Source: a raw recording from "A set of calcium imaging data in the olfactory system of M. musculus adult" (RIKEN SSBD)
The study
Two-photon GCaMP calcium imaging in living adult mice, covering sensory neurons in the nose, their axon terminals in olfactory bulb glomeruli, and mitral/tufted (M/T) cells. The collection compares activity during nasal airflow (natural breathing, artificial sniffing or continuous flow) and during odors at several dilutions.

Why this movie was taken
It is one of repeated trials at airflow rates including 50, 100 and 300 (probably mL/min). This is rate 50, field anterior1, trial 2, showing M/T cell dendrites in glomeruli; the GCaMP variant is not recorded. Both panels show the same 509 x 509 µm field (1.99 µm per pixel). Left: fluorescence in gray, fixed contrast. Right: dF/F against the mean of 0-9 s: black no change, red +30%, yellow +80%, white +150% or more, blue -25%, cyan -50%; 4 µm blur, detector offset not subtracted. There are 104 frames, 0.429 s apart, 0.0 to 44.2 s of a 45 s recording, as a 3-frame running mean. Stimulus times are not recorded; onset near 13 s is only inferred from sampled trials of the series, and the end is unknown. Motion and bleaching are not corrected. Single sniffs cannot be resolved; fast flicker or banding may be aliasing.

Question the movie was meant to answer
Does M/T dendrite fluorescence change during airflow at this rate, and if so where, when and in which direction?

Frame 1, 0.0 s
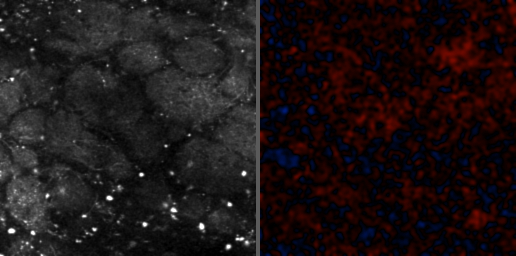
Mitral and tufted (M/T) cells each send an apical dendrite into a glomerulus, where its tuft receives glutamate from sensory axons that share one odorant receptor. GCaMP in these tufts brightens when calcium enters during synaptic drive and spiking, so each glomerulus reports one input channel. The tufts fill rounded domains, many roughly 60-120 µm across, separated by dim borders where unlabelled periglomerular interneurons and glia probably sit. The scattered bright puncta could be strongly labelled processes or autofluorescent granules; their brightness alone does not indicate activity.

In other work, many olfactory sensory neurons respond to airflow pressure as well as odor, and local inhibitory interneurons shape what reaches the M/T cells. Airflow could therefore excite some glomeruli and suppress others, and this trial tests that at rate 50.

For now the circuit is near its resting level, before the inferred onset. Most dF/F is weak and mottled, as expected from noise in dim tissue. A round glomerulus in the upper right and a small one at the lower right are slightly above their baseline mean, and a small one at the left edge is slightly below. These whole-glomerulus offsets probably reflect spontaneous or breathing-linked activity, although slow drift or bleaching could contribute.

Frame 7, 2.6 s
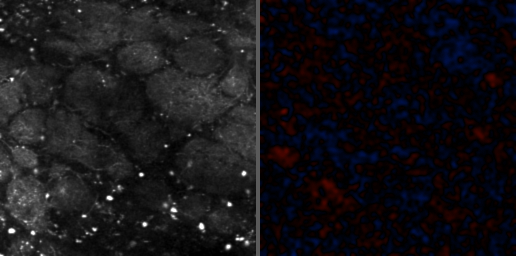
Before the inferred airflow onset, individual glomeruli drift up and down on their own schedules, so M/T tufts already carry modest spontaneous or breathing-linked calcium fluctuations. The upper-right round glomerulus loses its early elevation over about a second and sits slightly below its mean from 1.7 s. Meanwhile the small glomerulus near the left edge crosses from below to above its mean, and a round neighbour below it rises by 2.1-2.6 s. The small lower-right glomerulus stays up until about 1.7 s, then fades.

Opposite changes confined to separate glomeruli weaken bleaching as their explanation. They fit channels with independent sensory drive or local inhibition, though small focus shifts remain possible. The weak rise shared by much of the field at 0.0 s is gone by about 0.9 s, and that component could be an early bleaching or recording-start effect.

These swings are the background that any airflow response must exceed.

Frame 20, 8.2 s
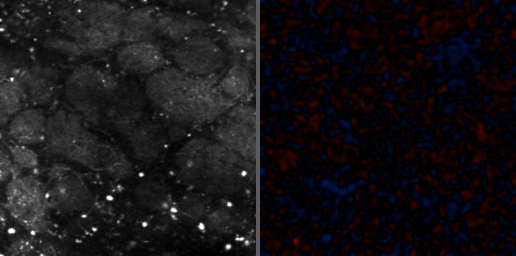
The M/T tufts are still in their pre-airflow regime: single glomeruli rise and fall for a second or two, with no coordinated response and no lasting change. Around 4.3 s the upper-right round glomerulus and a small one at the lower right brighten together, then return to about baseline by 5.1 s. The lower-right one's immediate neighbour is below its mean from 3.4 s, most clearly at 5.1 s, and recovers by 6.4 s. The round lower-left glomerulus that was up at 2.6 s is below its mean by 5.1 s.

Opposite swings in adjacent glomeruli could reflect separate receptor inputs, different phases of breathing-linked drive, or lateral inhibition through local interneurons. Aliased breathing could also produce such slow swings at this frame rate. Because each glomerulus is measured against its own 0-9 s mean, a dip may simply be the return from a high phase, so it does not by itself show inhibition. By 8.2 s most of the field is near baseline.

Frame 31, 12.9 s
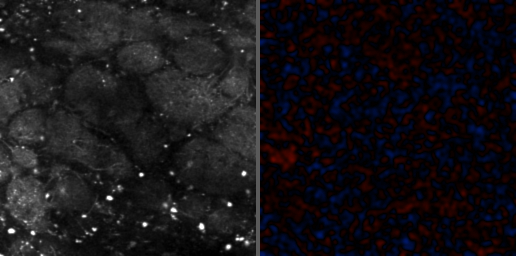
One small glomerulus near the left edge produces the strongest calcium transient so far. Its M/T tufts sit at baseline at 10.3 s, reach about +20% by 11.2 s, peak near +25% at 11.6 s and have mostly faded by 12.9 s. A narrow strip running from it toward the edge brightens in step, possibly an apical dendrite carrying the same activity. A burst of sensory input or M/T spiking would explain the quick rise, with calcium clearance and slow GCaMP unbinding shaping the decay.

The round lower-left glomerulus beside it sits about 3-5% below its mean from 9.4 to 12.0 s. The dip starts before the transient and does not deepen with it, so lateral inhibition from this neighbour is an unlikely main cause. Farther away, a small right-edge glomerulus is 6-9% up from 8.6 to 11.2 s, while the small lower-right one stays below its mean until about 12 s.

Repeat trials at this rate do not show the left-edge transient at this time. These events are local, mixed in sign and fading before the inferred 13 s onset, so they are probably spontaneous or breathing-linked. By 12.9 s, no coordinated airflow response is visible.

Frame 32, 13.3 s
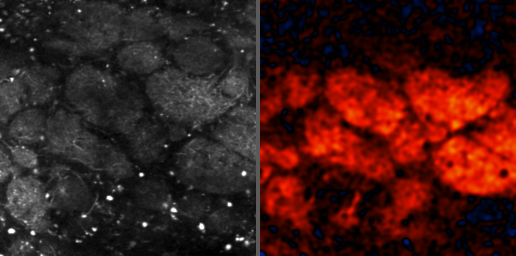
Airflow has probably just begun: within one frame, M/T tufts in many glomeruli take up calcium together, the first coordinated response here. The middle of the field goes from baseline to roughly +20-35%, strongest in the large right-side glomeruli. The averaging probably dilutes the true jump. Repeat trials at this rate and at higher rates jump in the same frame, so the event is locked to the protocol and not spontaneous. Such synchrony suggests shared sensory drive, as expected if airflow excites many receptor channels at once, though an odor trace in the air stream could also contribute.

The recruitment follows glomerular outlines and spares some units. The round glomerulus near the left edge stays near baseline between active neighbours, as does most of the round lower-left one, beside which a thin branching process, probably a dendrite, brightens. This patchwork, with structures holding position, argues against motion. The topmost glomeruli are also quiet, but their rows may have been scanned before onset.

Bright puncta remain as unresponsive holes, favouring autofluorescence or another stable signal. No clear suppression accompanies the onset.

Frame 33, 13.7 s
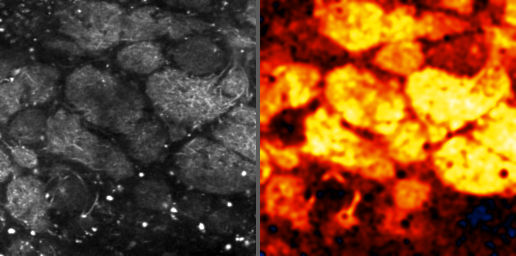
Airflow-locked excitation now spans most of the field, and it is graded by glomerulus. M/T tufts climb to about +90-100% in the large right-side glomeruli and about +70% in the large central one, while the small round unit at the edge of the large right-side glomerulus, the oval unit above centre and the bright lower-left one reach about +65%, +57% and +40%. The topmost glomeruli have joined at about +70%, one frame late, so they were probably scanned before onset rather than driven later. Much of the apparent climb could be the running mean stretching one fast step.

The upper-right round glomerulus manages only about +20%, with a sharp border against its strongly active neighbour, and the left-edge round one stays close to baseline. Weak receptor input or stronger local inhibition could explain either. Around the unresponsive round lower-left glomerulus, thin curved processes brighten while its core does not, so they are probably dendrites belonging to other, active channels. No convincing suppression is visible; the small lower-right glomerulus is a few percent low, but within the range of its swings before onset.

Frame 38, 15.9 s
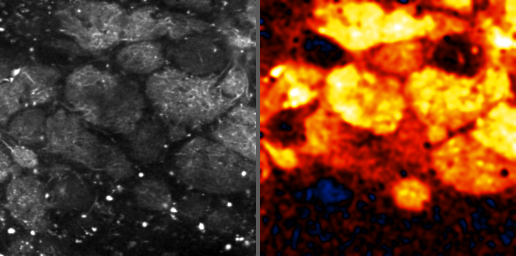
Airflow-locked excitation peaks near 14.6 s and then falls at a rate particular to each glomerulus. M/T tufts in the topmost, right-edge and large right-side glomeruli exceed +150%, while the large central and lower right-side ones peak nearer +130% and the small round one below centre near +90%. By 15.9 s the elongated glomerulus at lower centre-left is down to about +50%, its central neighbour to about +30%, and the bright lower-left one is almost at baseline. The large central glomerulus, the topmost ones and several on the right stay near +80-100%. The small round units below centre and beside the large right-side glomerulus keep about three quarters of their peak. Slow GCaMP decay alone would not readily produce such differences, so adaptation, feedback inhibition or differing input durations probably contribute.

A slight suppression now appears. The round lower-left core falls below baseline from 14.6 s and reaches about -6 to -8%, little deeper than its dips before airflow, while its neighbours are near peak. The dim unit beneath the topmost glomeruli loses all of its weak excitation, with parts just below baseline. Lateral inhibition or reduced sensory drive is plausible. The upper-right round glomerulus peaks at only about +40% before nearing baseline; a thin process newly visible inside it leaves a small shift of the tissue possible.

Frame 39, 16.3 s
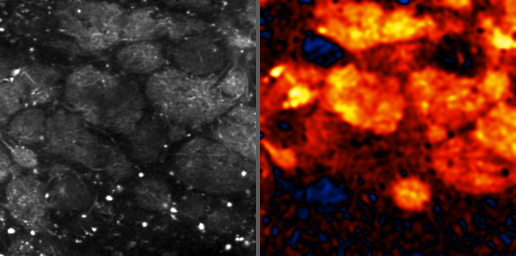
Excitation is now collapsing across most channels together: within about 0.4 s, M/T tufts in the large central and right-side glomeruli fall from roughly +75-100% to +40-50%. The elongated lower centre-left glomerulus and the oval one above centre drop to about +20-25%, and parts of the central region are nearly back to baseline. A shared fall suggests waning sensory drive, through receptor adaptation or the end of a flow or breathing phase, with feedback inhibition possibly adding to it; the movie cannot separate these.

The small round glomerulus below centre loses less, from about +64% to +53%, and a small unit near the left edge stays close to +80-100%, so some channels probably keep receiving input. The central domain's left rim stays brighter than its right side, perhaps because two glomeruli or differently active tufts adjoin there.

The dim unit beneath the topmost glomeruli now dips below baseline across most of its area, by about 4%, and the round lower-left core stays about 7% low. Both are shallow beside the excitation around them, but they follow glomerular outlines.

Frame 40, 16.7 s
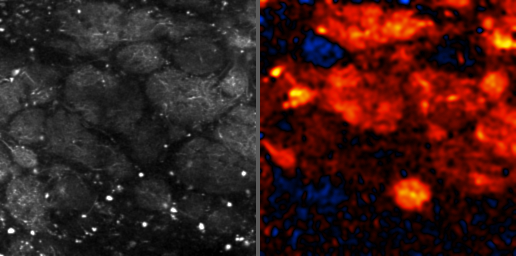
Excitation keeps draining from most channels, and the spread in their decay rates is widening. M/T tufts in the large lower right-side glomerulus fall from about +30% to +15%, and those in the large central and upper right-side ones to roughly +20-25%. The small round glomerulus below centre holds near +50%, and the small round one beside the large right-side glomerulus declines to about +45%, proportionally less than the large ones. A single shared calcium-clearance rate would not readily explain this, so input or inhibition probably still differs between channels.

Inside the large right-side glomerulus, short streaks stay near +40% while surrounding tuft fades to below +20%, perhaps because individual dendrites keep firing or clear calcium more slowly. The tissue has also moved sideways by about half a micrometre since onset, which can exaggerate thin structures but not whole glomeruli.

The dim unit beneath the topmost glomeruli sinks further, to about -8%, now well outside its fluctuations before onset. The upper-right round glomerulus has only returned to baseline, with patches slightly below it, and the bright lower-left one likewise, so suppression is not clearly spreading.

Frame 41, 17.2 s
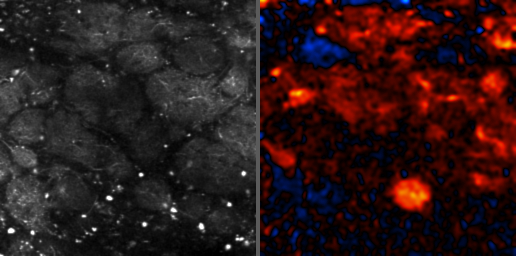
The widespread excitation is now nearly spent, leaving activity in a few channels and individual processes. M/T tufts in the large central glomerulus fall from about +25% to +10-15%, shrinking the gap between its left rim and right side, and the topmost glomeruli drop to roughly +15%. The small round glomerulus below centre still holds about +45%, so its tufts probably keep receiving input or escape the inhibition that may be quieting others.

Within the large right-side glomerulus, the short streaks fade more slowly than the surrounding tuft. They could be thicker dendrites, whose lower surface-to-volume ratio slows calcium clearance, or branches of M/T cells that are still firing; the small lateral shift of the tissue may add to their contrast.

Suppression persists in the dim unit beneath the topmost glomeruli, at about -10%, and more shallowly in the lower-left core. The upper-right round glomerulus is only about 1% below baseline, too little to count. Inhibition outlasting the drive would fit the dim unit, but lower-than-baseline sensory input would too.

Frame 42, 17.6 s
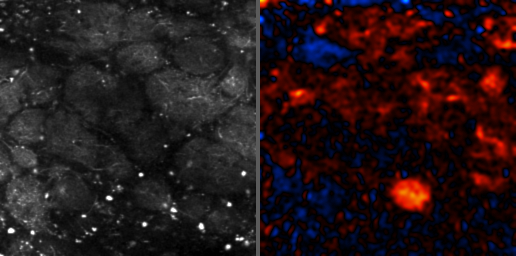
The broad excitation is in its tail, leaving a few channels still active. M/T tufts in the large central glomerulus slip from about +12% to +6%, a smaller step than before, as expected when calcium clearance approaches baseline with little new drive. Two small left-side units also fade: the hot one near the left edge falls from roughly +40% to below +30%, and the one just above the bright lower-left glomerulus roughly halves.

The small round glomerulus below centre is still above +40%, slipping only slightly. Clearance alone should pull such a signal down faster, as it has in its neighbours, so calcium is probably still entering there. If airflow is still on, this channel may be sustained and most others phasic, but input private to this glomerulus would look the same. The streaks in the large right-side glomerulus also persist.

The dim unit beneath the topmost glomeruli stays about 10% below baseline. Repeat trials at this rate show a dip of about that depth there at the same time, so it is an airflow-linked suppression rather than chance drift. The upper-right round glomerulus remains within about 2% of baseline.

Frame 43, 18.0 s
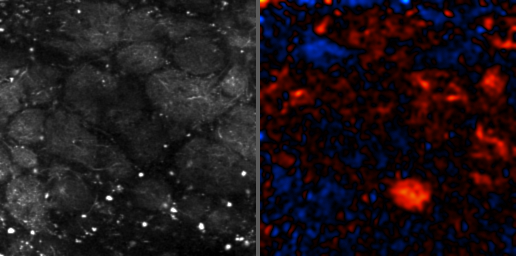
Most M/T tufts have nearly finished clearing their airflow-evoked calcium, and the longest-lasting channel keeps declining. The small round glomerulus below centre slips from about +42% to +34%, a larger step than the last two but part of a slow fall since its peak. Its input is probably waning too, so it looks like a slowly adapting channel rather than a tonic one, though one small step cannot settle this. The small round unit beside the large right-side glomerulus barely fades, staying near +22-25%.

In the large right-side glomerulus, tuft between the streaks loses a little more of its residual signal, while the streaks and the curved process nearer the right edge keep their shape and most of their strength. Such persistence fits sustained firing or slow clearance in particular dendrites, but the small lateral shift of the tissue since onset could also hold up such thin contrasts.

The upper-right round glomerulus edges to about 3% below baseline. This could be residual inhibition or reduced drive, but its swings before onset were as large, so this frame alone does not show suppression.

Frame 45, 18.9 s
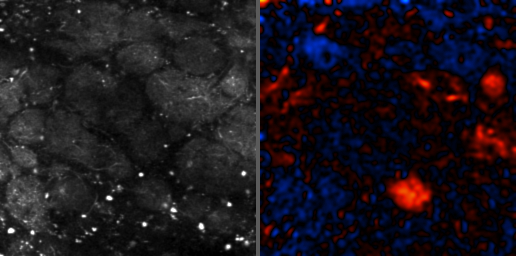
Calcium from the airflow response has now nearly cleared from most M/T tufts, and the channels are separating into three states. The large central and topmost glomeruli slide to baseline. The small round glomerulus below centre holds near +35% after its step down, and the small round one beside the large right-side glomerulus stays near +23%, filling its outline more evenly. Whole-glomerulus plateaus like these fit continuing sensory input better than a shift of the tissue.

In the right-edge glomerulus, tuft around the curved process holds near +15% by 18.9 s while tissue elsewhere fades, so weak drive may still be reaching it. The streaks in the large right-side glomerulus still persist as their surroundings empty.

The third state is suppression. The dim unit beneath the topmost glomeruli stays about 10% low. The upper-right round glomerulus sinks to about -6% across its area, and the oval unit beside it reaches about -2%. The upper-right dip is shallow, but repeat trials at this rate also put that glomerulus below baseline at this time, so inhibition or reduced sensory drive is likelier than drift or bleaching.

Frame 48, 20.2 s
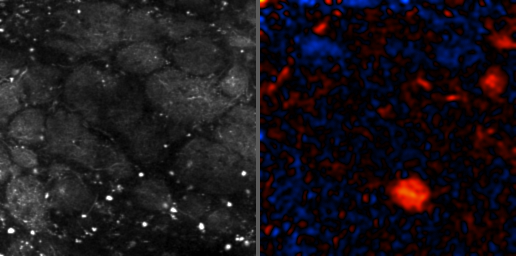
Most M/T tufts have returned to near baseline, leaving a few independently active channels. The small round glomerulus below centre holds at about +35%, so its earlier step down has not become a steady decay. Calcium is probably still entering there, which again favours sustained or slowly adapting drive. The small round one beside the large right-side glomerulus also holds, at about +20-25%.

The right-edge glomerulus loses much of its residual signal by 20.2 s. Meanwhile a small unit at the upper right edge, which had decayed to about +4%, climbs back to about +16%, mostly after 19.3 s. Repeat trials at this rate show it rising at the same time, so its second wave is probably airflow-linked, perhaps through slow fluctuation or aliasing of a rhythmic drive, rather than spontaneous.

Suppression eases only slightly. The dim unit beneath the topmost glomeruli goes from about -10% to -8%, the lower-left core recovers to about -2%, and the upper-right round glomerulus stays near -5%. The streaks in the large right-side glomerulus finally weaken, as slow calcium clearance in dendrites would predict; the sideways shift has not reversed, so it cannot be the streaks' only cause.

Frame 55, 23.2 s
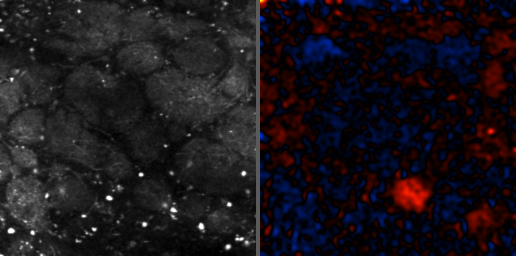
The two longest-lasting channels are now losing calcium, but at different times and rates, so each glomerulus's drive probably wanes on its own schedule. The small round one beside the large right-side glomerulus first strengthens to about +33% near 21.4-21.9 s, then falls to below +10% by 23.2 s. That rise before the fall argues for renewed input or spiking rather than passive clearance alone. The one below centre declines more gradually, from about +36% to +24%, so calcium entry there is probably still partly sustained.

Elsewhere, M/T tufts show local events. The small oval glomerulus just above the bright lower-left one rises to about +20% at 21.0 s and is quiet by 22.7 s, while the small lower-right one rises to about +10-13% from 21.0 s and stays up. Both resemble pre-airflow activity. The round left-edge glomerulus creeps up by a few percent.

The upper-right round glomerulus and the dim unit beneath the topmost ones remain about 4-5% and 7-8% low, with little recovery, which suggests a prolonged reduction in drive or prolonged inhibition rather than brief dips. The large right-side streaks keep fading.

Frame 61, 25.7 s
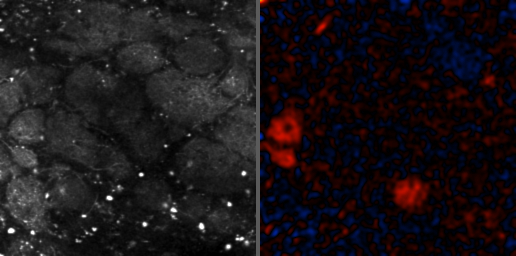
Airflow has probably just ended, and the circuit answers with excitation in channels it had barely driven. M/T tufts in the round left-edge glomerulus, only weakly excited at onset, climb from about +5% at 23.2 s to +12% at 24.5 s and +17% at 25.7 s. The small oval glomerulus below it stays low until 25.3 s, then jumps to about +18% by 25.7 s. The round unit's rise recurs at this time in all repeats at this rate. In single trials at rates 100 and 300, the longer-lasting broad excitation collapses between about 23.6 and 24.9 s, placing an offset near 23.5 s. The rise is therefore probably an off-response, through release from inhibition or renewed sensory drive. M/T cells signalling a stimulus decrement are known for odor [PMC6397952].

Suppression lifts at the same moment. The dim unit beneath the topmost glomeruli goes from about -8% to baseline, mostly after 24.5 s, again in every repeat, while the upper-right round one stays about 4% low. The glomerulus below centre drops from about +24% to +16%, consistent with losing residual airflow drive. A short process near the topmost glomeruli stays bright by itself; the small lasting sideways shift of the tissue may explain it.

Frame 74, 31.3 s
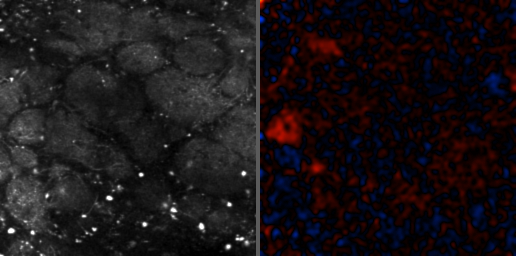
The last airflow-era channel falls silent while the late left-edge activity peaks and begins to fade. M/T tufts in the glomerulus below centre hold near +16% until 27.0 s, then fade to about +4% by 31.3 s, so the sustained drive has nearly ended. The small round glomerulus beside the large right-side one, once also long-lasting, drops below its mean from 29.2 s, reaching about -10%.

The left-edge pair separates. The small oval peaks near +35% at 26.6 s, along with the strip leading to it, then falls below baseline by 30.5 s. Its round neighbour peaks near +20% at 27.0 s and eases to about +14%. Separate inputs explain this best; lateral inhibition from the still-active neighbour could add to the oval's dip, but so could loss of tonic drive.

The small lower-right glomerulus rises by about 12-15% around 27.0-28.7 s, and the upper-right round one's long dip has lifted by 29.6 s. The dim unit beneath the topmost glomeruli, suppressed during the response, now sits about 7-8% above baseline. The repeats show a similar overshoot, so it is probably post-airflow rebound or renewed input. A small unit at the upper rim of the round lower-left glomerulus begins to brighten from 30.9 s.

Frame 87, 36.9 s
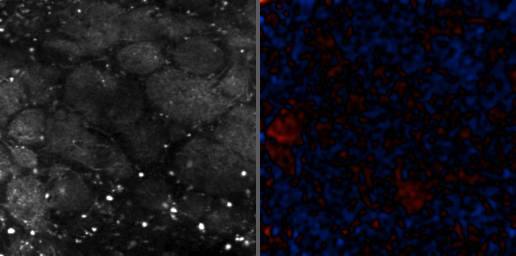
The network is in a state of local, independent activity, with no field-wide change. M/T tufts in the round left-edge glomerulus fade slowly, from about +14% to +7% by 36.9 s, as expected of a decaying late response. The small oval below it sits at about -10% from 33.0 to 36.0 s, then crosses just above baseline within about a second while its neighbour is still active. That reversal weakens steady lateral inhibition from the round glomerulus as the main cause; the oval's own fluctuating drive, or transient inhibition, fits better.

A small unit at the upper rim of the round lower-left glomerulus peaks at about +20% near 31.7-32.2 s and is nearly silent by 33.0 s, while the small lower-right glomerulus is up by 5-8% at 32.6-34.3 s. The glomerulus below centre keeps a weak residue of about +4-6%.

The upper-right round glomerulus dips again, to about -5% by 36.9 s. Much of the field drifts about 1% low at the same time, so a little focus or brightness drift may contribute.

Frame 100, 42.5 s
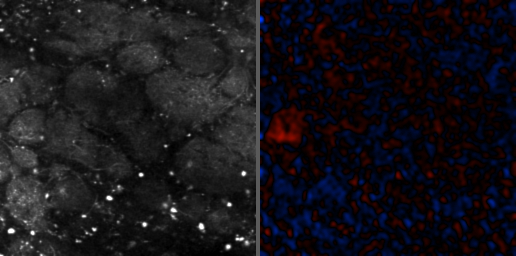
Local, independent activity continues to the end of this stretch, and the left-edge pair shows it best. M/T tufts in the round glomerulus weaken from about +7% to +2-4% by 38.6-39.5 s, then recover to about +10% by 41.6 s, so some fluctuating drive still reaches it. The small oval below sits under baseline at 38.2-39.0 s, rises to about +10-12% at 39.5-39.9 s, eases to about +8% by 41.6 s and is nearly silent by 42.5 s. The oval therefore peaks before the round one recovers, and the two show no consistent relation. That fits separate inputs better than either shared drive or fixed mutual inhibition.

The glomerulus below centre loses its last few percent by 38.6 s. The round lower-left core, slightly suppressed during the airflow response, dips again to about -4% by 42.5 s, without any widespread excitation that could recruit lateral inhibition; reduced tonic drive or spontaneous fluctuation is plausible.

The slight field-wide low at 36.9 s lifts by 39.5 s, which weakens bleaching as its cause.

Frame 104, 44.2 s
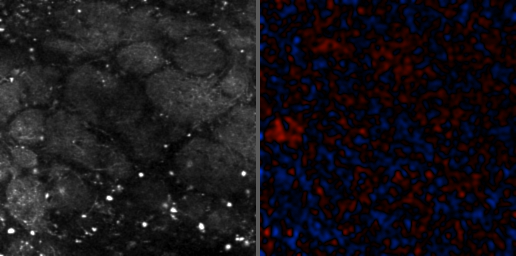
The recording ends with the M/T network still showing weak, channel-specific fluctuations and no return of the broad airflow response. M/T tufts in the round left-edge glomerulus weaken from about +9% to +4-5% by 42.9-43.3 s, then regain about +8% by 44.2 s. This waning and recovery fits fluctuating sensory input, with aliased breathing possible. The small oval below stays near baseline, so the two channels are again separate.

The round lower-left core climbs out of its dip of about 4% within about a second, consistent with a brief loss of tonic drive or passing inhibition. The bright lower-left glomerulus stays 2-3% low, and the oval above centre rises by about 4%, too little to interpret. Mean fluorescence across the field is back at its starting level, so bleaching is minor.

Overall, this trial shows one fast, widespread excitation, graded by glomerulus and decaying at different rates, then shallow suppression in a few units, and a weak late rise near the left edge that fits airflow ending. Its timing matches the repeats, but the unrecorded stimulus times leave the link to airflow inferred.

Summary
Each mitral/tufted (M/T) cell sends an apical dendrite into one glomerulus, where sensory axons sharing one receptor drive it and interneurons restrain it. GCaMP reports the resulting calcium.

Until 12.9 s, single glomeruli rose and fell separately, including a +25% transient near the left edge at 11.6 s. At 13.3 s, tufts in many glomeruli took up calcium together. By 14.6 s the topmost and right-side glomeruli exceeded +150%, the large central one reached about +130%, the upper-right round one about +40%, and the left-edge round one only about +15%.

Calcium then fell at channel-specific rates, with most glomeruli near baseline by 18-19 s. The one below centre was still near +35% at 20 s and +24% at 23.2 s, fading to a few percent by 31.3 s. The dim unit beneath the topmost glomeruli went to about -10% (17-19 s), and the round lower-left core to about -7%. From about 23.6 s the left-edge round glomerulus rose to about +20%, the small oval below it followed, and the dim unit recovered. Later activity was weak and local.

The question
Yes for the change; attribution to airflow is inferred. M/T dendrite fluorescence rose across most glomeruli in the 13.3-14.6 s frames, strongest in the topmost and right-side ones. The 15.9-18.9 s frames show uneven decay, and the 17.6 s frame shows the glomerulus below centre outlasting most of the rest.

Decreases were few and shallow: about -10% beneath the topmost glomeruli, -7% in the round lower-left core and -6% in the upper-right round one. The first recurs in every repeat; the second is little deeper than its swings before onset.

Stimulus times are unrecorded, but all trials examined jump in the same frame. In single trials at rates 100 and 300 the excitation lasts longer, then collapses at about 23.6-24.9 s, so airflow probably runs from about 13 to 23.5 s. At rate 50 most channels therefore adapt while flow continues. Elsewhere, airflow drove sensory axons in about half of glomeruli and M/T dendrites in about 80% [PMC13116878]. One trial per higher rate cannot establish flow dependence, and an odor trace is not excluded.

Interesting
1. Phasic and sustained channels. Most glomeruli responded briefly; the one below centre outlasted them by many seconds, in every repeat at this rate. It may receive slowly adapting sensory input or weaker inhibition. The difference in decay is clear, its cause is not. Imaging sensory axon terminals and M/T tufts together, with varied flow durations, would locate it.

2. Suppression beneath the topmost glomeruli. This unit was briefly excited, sank to about -10%, recovered after 24.5 s and overshot to about +8%, similarly in all repeats. Confidence is high that it follows the protocol, low for the mechanism: lateral inhibition is possible, but M/T calcium suppression to odor was nearly always matched by reduced glutamate input [PMC8059884]. Glutamate imaging while blocking GABA receptors locally would separate them.

3. A probable off-response. The left-edge round glomerulus was weak at onset and rose from about 23.6 s in every repeat, when excitation collapses at higher rates. Release from inhibition or a receptor channel driven by falling flow could explain it. Confidence is high in the timing, moderate in the link to airflow ending. Recorded valve and respiration signals, with varied flow durations, would test it.

